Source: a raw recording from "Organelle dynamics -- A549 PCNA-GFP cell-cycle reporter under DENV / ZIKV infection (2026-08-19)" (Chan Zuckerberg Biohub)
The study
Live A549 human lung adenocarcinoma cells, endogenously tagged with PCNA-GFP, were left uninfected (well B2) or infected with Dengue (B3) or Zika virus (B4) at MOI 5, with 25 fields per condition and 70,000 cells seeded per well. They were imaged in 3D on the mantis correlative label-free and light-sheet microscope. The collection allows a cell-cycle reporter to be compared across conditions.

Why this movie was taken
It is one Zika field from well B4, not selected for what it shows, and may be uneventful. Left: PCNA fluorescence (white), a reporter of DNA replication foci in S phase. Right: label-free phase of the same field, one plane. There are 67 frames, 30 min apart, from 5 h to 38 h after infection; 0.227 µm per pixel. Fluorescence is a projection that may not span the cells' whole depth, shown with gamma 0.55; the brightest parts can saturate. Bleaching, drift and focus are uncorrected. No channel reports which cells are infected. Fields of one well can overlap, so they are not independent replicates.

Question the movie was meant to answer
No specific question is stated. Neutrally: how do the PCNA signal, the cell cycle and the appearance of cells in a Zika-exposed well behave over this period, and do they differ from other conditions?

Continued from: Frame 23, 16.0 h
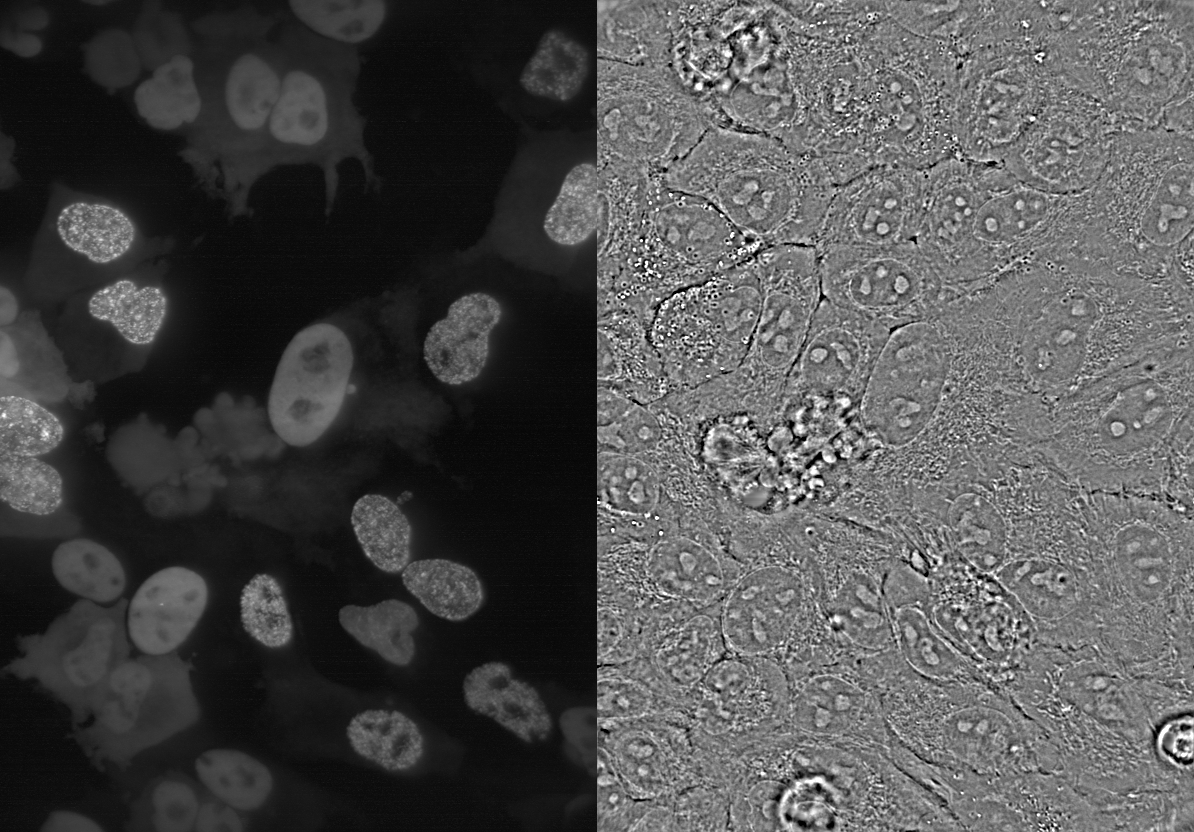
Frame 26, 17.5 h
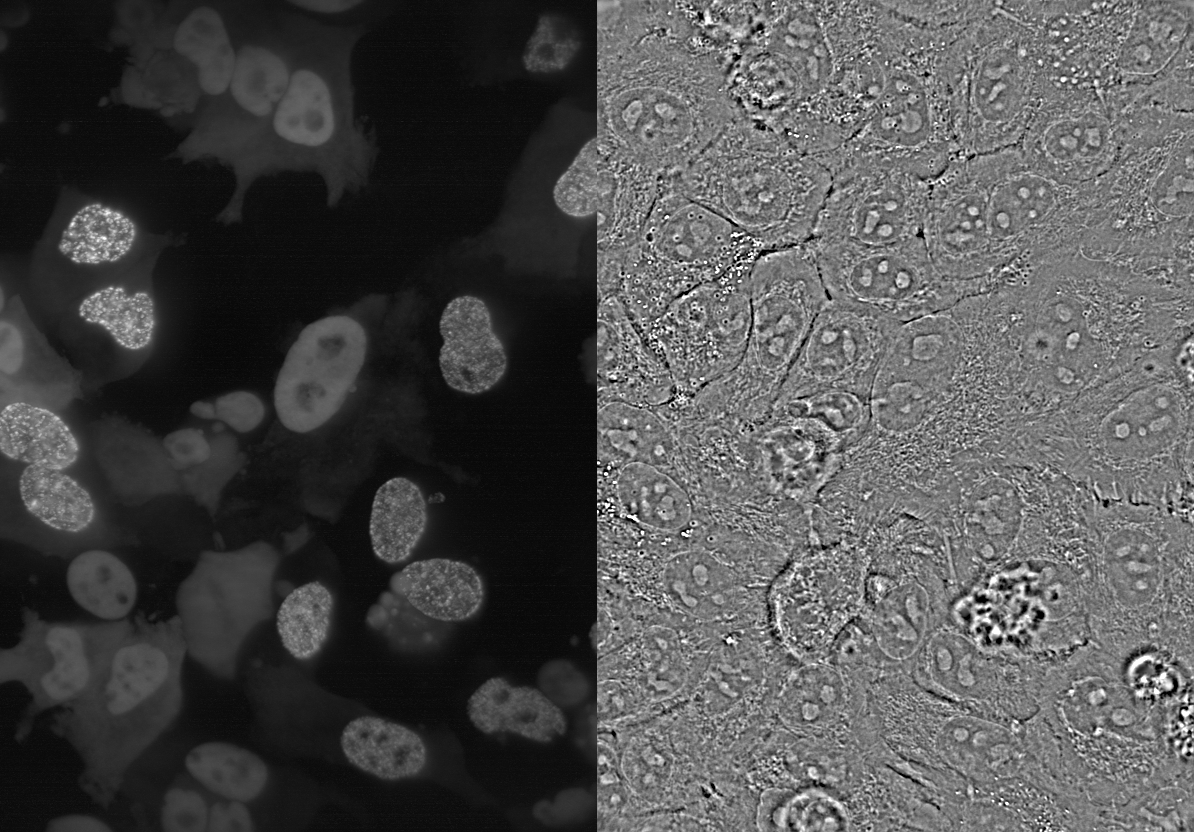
A third neighbour now follows the S-to-M path, while another cell dies abruptly. The late-S nucleus loses its last pinpoint foci by 16.5 h, stays smooth through 17.0 h, and by 17.5 h its PCNA floods a retracting cell body, so the nuclear envelope has probably broken down after roughly an hour of G2. The earlier lower-left daughters concentrate PCNA in expanding, irregular nuclei, though much remains cytoplasmic. The two upper-left S-phase nuclei coarsen their foci, consistent with a shift toward later-replicating chromatin.

The triangular nucleus beside the lower-right S-phase pair, which replicated from 7.5 h and has been nearly smooth since 13.5 h, breaks into bright bodies between 16.0 and 16.5 h as its cell becomes a granular, blebbing mass. This is probably apoptosis, about 3 h after its foci faded early and without any mitosis, so a failed S phase could have preceded it; an infectious cause remains unproven.

The central blebbing cell is still ambiguous. Its PCNA gathers into several bodies at 17.0 h, then two main ones by 17.5 h, with partial flattening. Re-import into misshapen daughter nuclei seems likeliest, but apoptotic fragmentation is not excluded.

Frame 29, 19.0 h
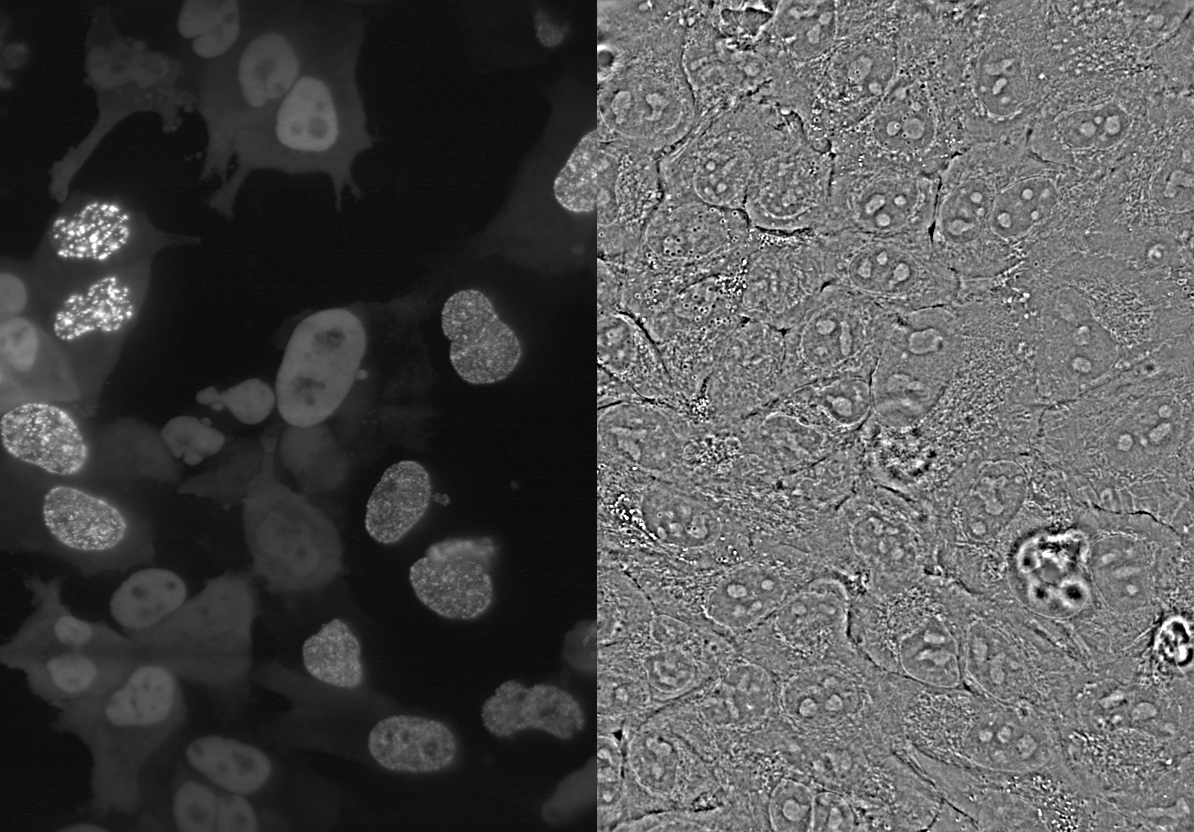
The third neighbour completes mitosis, and late replication advances elsewhere. Its dispersed PCNA is split between two blebbing masses at 18.0 h; both flatten by 18.5 h and remain spread at 19.0 h. Blebbing is thus compatible with successful cytokinesis here, not a reliable death sign. One daughter shows a faint nuclear outline, but PCNA is still largely cytoplasmic. An unlabelled upper-left cell shows a metaphase plate at 18.0 h and leaves two adjacent daughter nuclei by 19.0 h.

The upper-left S-phase pair gathers PCNA into large, bright sites by 18.5 h, as late-replicating chromatin is copied; the uppermost nucleus of the left-edge pair starts coarsening too.

The ambiguous central nuclei keep their PCNA and lobed shapes, favouring misshapen post-mitotic nuclei, while a granular round body beside them moves away, possibly a dead cell. One lower-left daughter's constricted nucleus now appears as two bodies. Segregation errors are plausible, but this aneuploid line can make them without Zika.

The fragmented lower-right cell compacts into a refractile remnant over its still-replicating neighbour.

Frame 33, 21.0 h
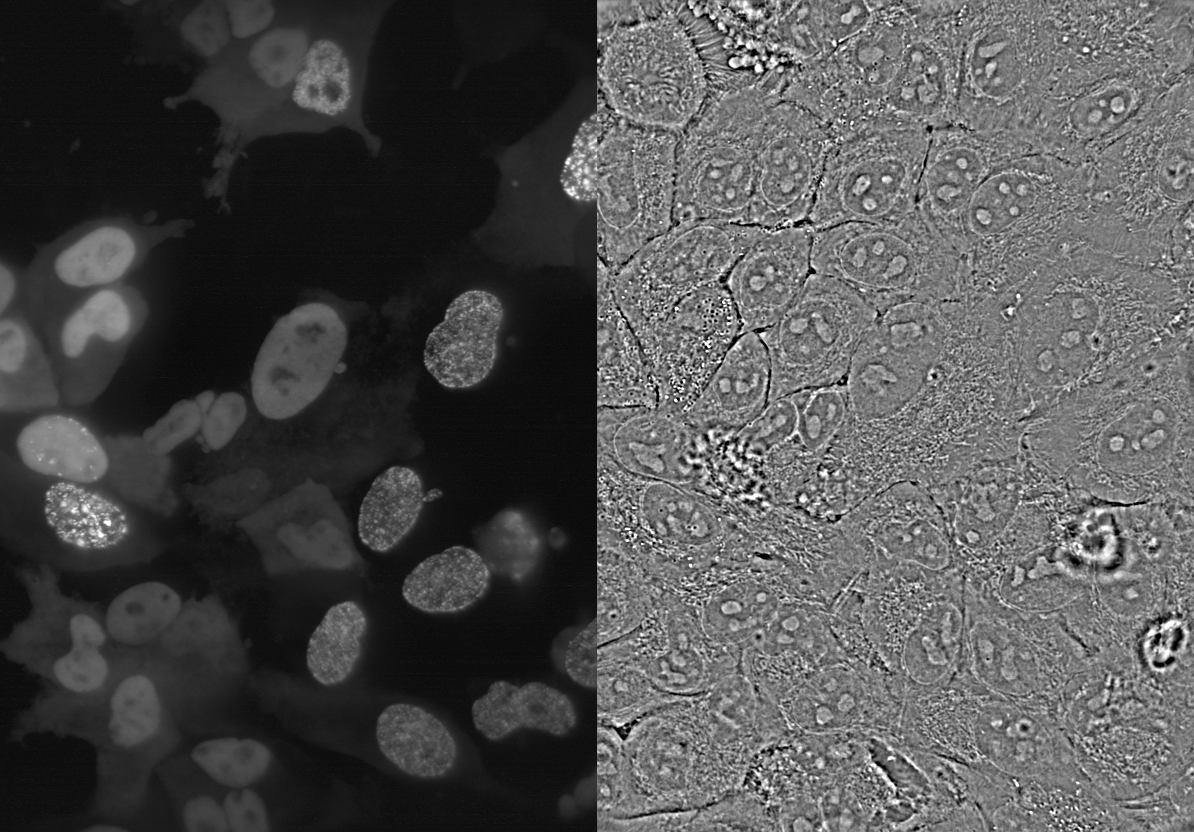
Late replication now resolves rapidly in a small group of cells, while a neighbour of theirs dies. The upper of the upper-left pair loses nearly all its bright foci by 19.5 h. Its partner still has a few large late-replicating sites then, but only pinpoints at 20.0 h and none by 20.5 h. Diffuse PCNA rises as each finishes, consistent with clamp unloading, and both nuclei remain smooth, probably in G2. The upper left-edge nucleus reaches the sparse-dot stage at 21.0 h while its neighbour coarsens. A top nucleus enters S phase abruptly by 19.5 h.

Beside the left-edge pair, a dim, flat cell with mainly cytoplasmic PCNA turns abruptly granular and blebbing at 20.5 h, probably apoptosis; whether it was infected is unknown.

The two central misshapen nuclei settle into adjacent, sharply bordered cells, making death unlikely and completed division probable; small PCNA bodies between them are probably micronuclei. The granular sphere beside them floats away, supporting a separate dead cell. An unlabelled upper-left cell rounds up on retraction fibres by 21.0 h, probably entering mitosis. The lower-left daughter's two nuclear bodies look joined, so that nucleus is probably constricted rather than divided.

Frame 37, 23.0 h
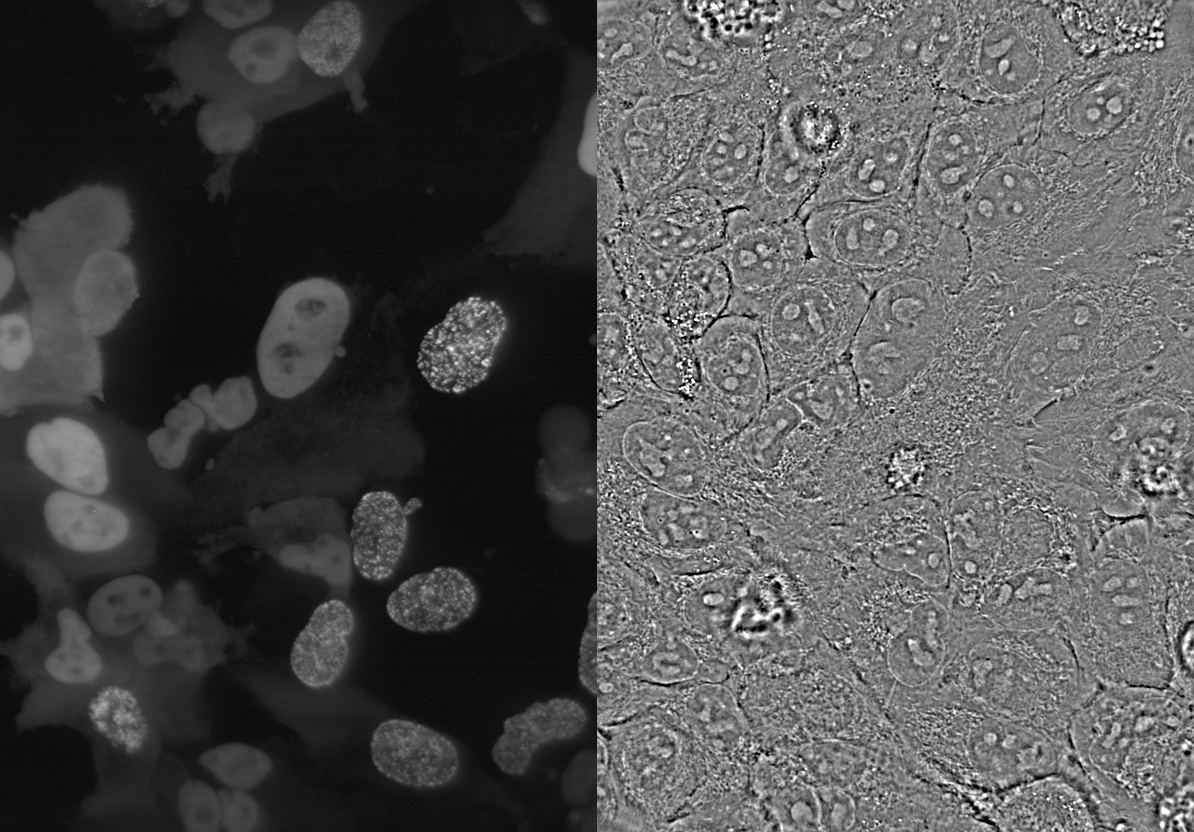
The two upper-left cells carry their closely timed replication programmes into mitosis together. By 21.5 h both have rounded and dispersed their PCNA, and a darker band crosses each, probably a metaphase plate. That is about 1-1.5 h after their last foci, so they show no prolonged G2 arrest. By 22.0 h they have split into blebbing masses, which flatten by 23.0 h with PCNA still mostly cytoplasmic, so nuclear re-import is incomplete.

The left-edge nuclei finish S phase in sequence. The upper is smooth by 22.0 h, while the lower goes from dense, coarse foci at 21.5 h to nearly none by 22.5 h. A right-edge nucleus also clears its foci, and the bilobed one coarsens. A lower-left nucleus, a daughter of the cell that split at 15.0 h, gains clumped foci by 22.5 h, so it enters S phase after a G1 of about 7.5 h.

Two neighbouring cells are lost. The granular cell beside the left-edge pair breaks into refractile remnants by 22.0 h. Next to it, a cell with a dim, oval nucleus turns granular at 21.5 h and shrinks to a small compact body by 22.5 h, probably also dying. Infection of either is unknown.

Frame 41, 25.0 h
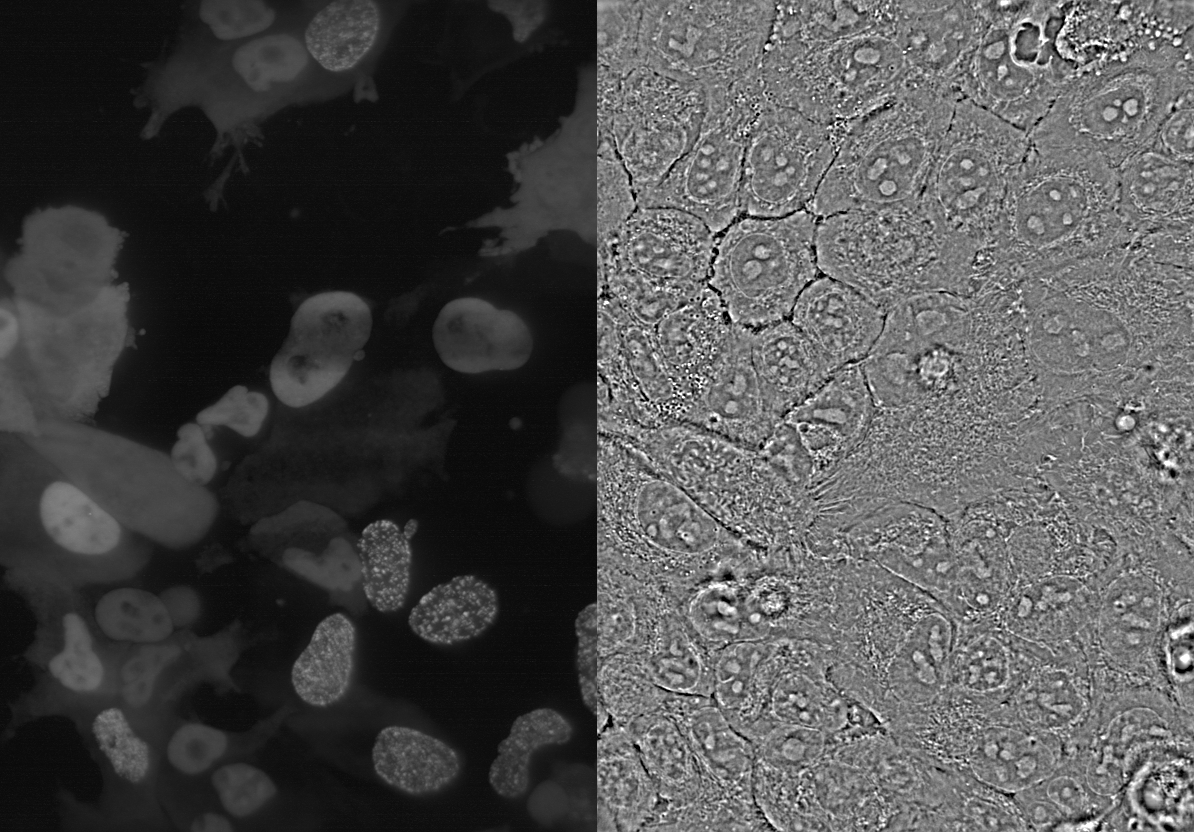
The bilobed nucleus beside the large smooth one completes S phase, giving a near-complete duration: it began between 12.0 and 12.5 h and ends about 12 h later. Its foci merge into fewer, larger late-replicating sites by 24.0 h, only a few dots remain at 24.5 h, and PCNA is smooth at 25.0 h. Replication thus takes many hours, whereas final clamp unloading is quick.

The upper left-edge cell holds PCNA in its nucleus until 24.5 h, then floods an elongated cell body at 25.0 h, so its envelope has probably broken down. Its G2 of about 3 h is longer than the earlier hour or so, but one cell cannot show a virus-induced delay. Its neighbour stays smooth. A right-edge cell rounds at 24.0 h, then spreads with dispersed PCNA, probably after mitosis. An unlabelled upper-left cell also rounds and appears to divide by 24.5 h.

The lower-left nucleus's clumped foci become finer, favouring recent S-phase entry. The large smooth nucleus develops a waist but keeps its PCNA, so this is reshaping, not division.

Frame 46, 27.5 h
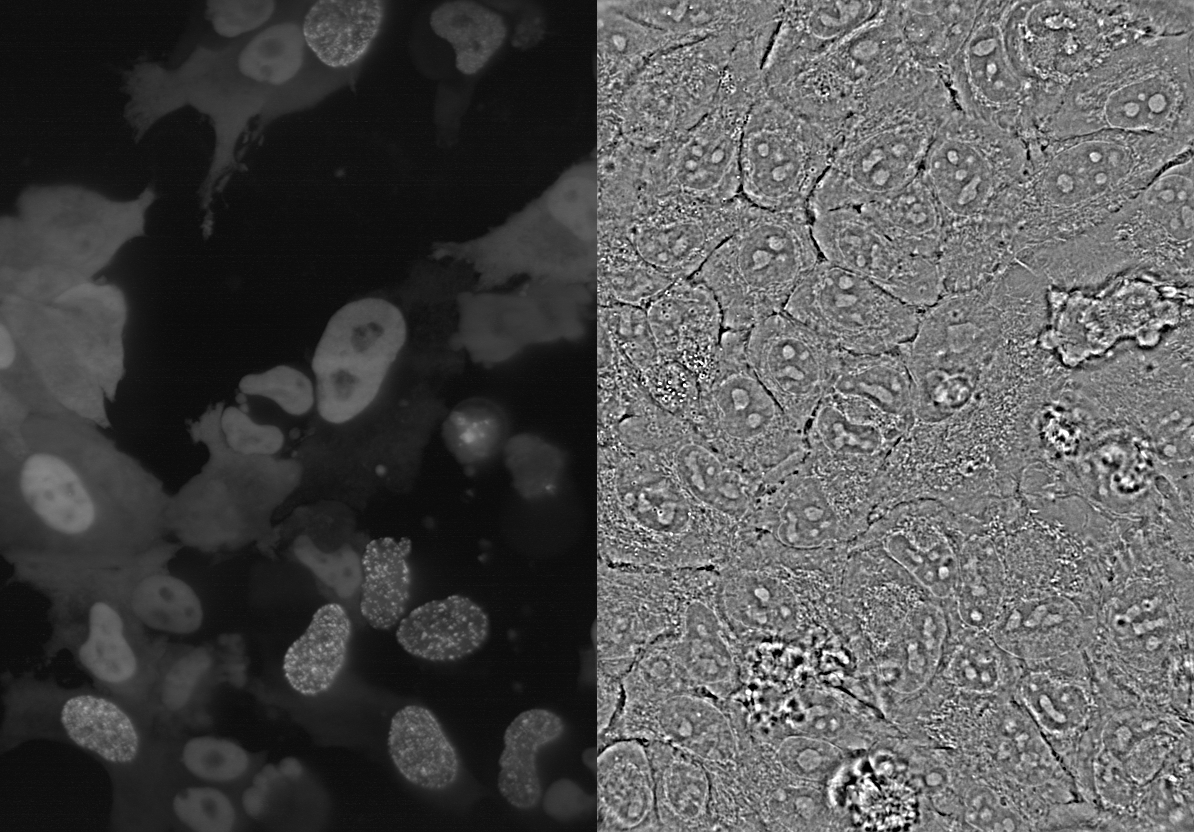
G2 is becoming longer and more variable, though mitosis still works. The upper left-edge cell splits into two blebbing masses by 25.5 h and both are flat by 26.5 h, confirming its division. The bilobed nucleus, focus-free since 25.0 h, disperses its PCNA into a retracted, thick cell by 27.5 h, probably mitotic entry after about 2.5 h. The lower left-edge cell has stayed smooth for roughly 5 h without dividing. Infection, accumulated DNA damage or light stress could delay these cells; three cells cannot say which.

The lower-right S-phase pair is the binucleate cell with the satellite micronucleus, which has carried foci since 6.5 h and so has been replicating for about 21 h. Its foci fade in both nuclei together between 25.5 and 26.5 h and return by 27.0 h, while an adjacent S-phase nucleus stays sharp. Clamps were therefore probably unloaded and reloaded across both nuclei, as a shared cytoplasmic signal or checkpoint could do, though a local change in height is possible.

The upper-left daughters, separate since 22.0 h, still hold much of their PCNA in the cytoplasm. A dim lower-left cell turns into a granular, fragmented mass by 27.5 h, probably apoptosis. Round bodies with clumped PCNA farther right probably drifted in already dead.

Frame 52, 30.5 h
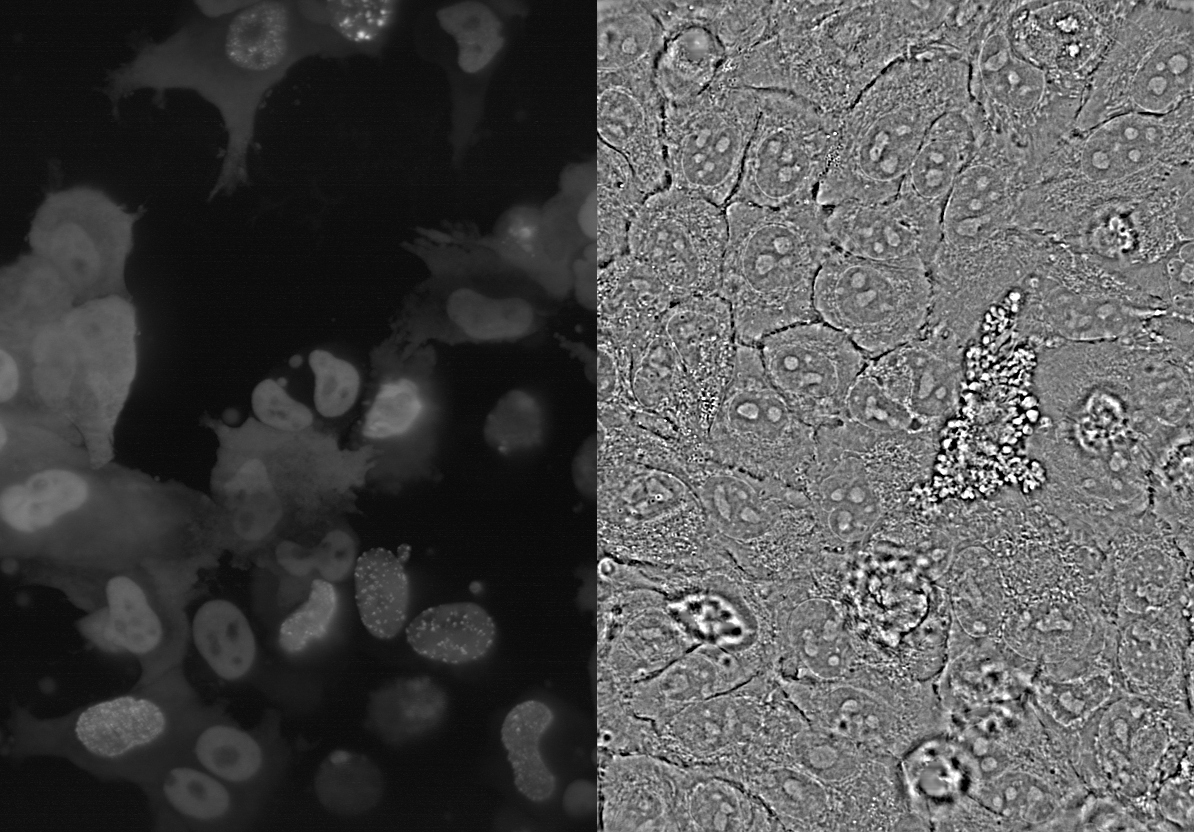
Death has become the main change: three PCNA-reporting cells collapse within 1.5 h, at least two of them while replicating. The bottom S-phase nucleus still has sharp foci at 29.0 h, then by 29.5 h is a shrunken, smooth mass in a granular cell, and only faint PCNA remains by 30.5 h. Its elongated neighbour to the upper left shrinks and blurs its foci at 30.5 h beside a blebbing mass. These two are sisters: born at 9.5 h, they began replicating together by 14.0 h and die within an hour of each other after about 15-16 h in S phase, so a shared history may partly explain the clustering. The large smooth nucleus, undivided since 5 h, condenses at 30.0-30.5 h as its broad cell becomes a blebbing remnant. Apoptosis is likely, without detectable G2 or mitosis first. Advancing infection, replication stress and light damage all remain possible causes.

Cycling continues elsewhere. The bilobed cell splits by 28.0 h and one daughter's nucleus has clearly re-imported PCNA by 30.5 h. A top nucleus gains foci by 30.5 h, probably entering S phase, while its neighbour gathers late-replicating sites. The binucleate pair's foci thin again, about 24 h into S phase. The lower left-edge nucleus has now stayed smooth for about 8 h, strengthening the case for prolonged G2.

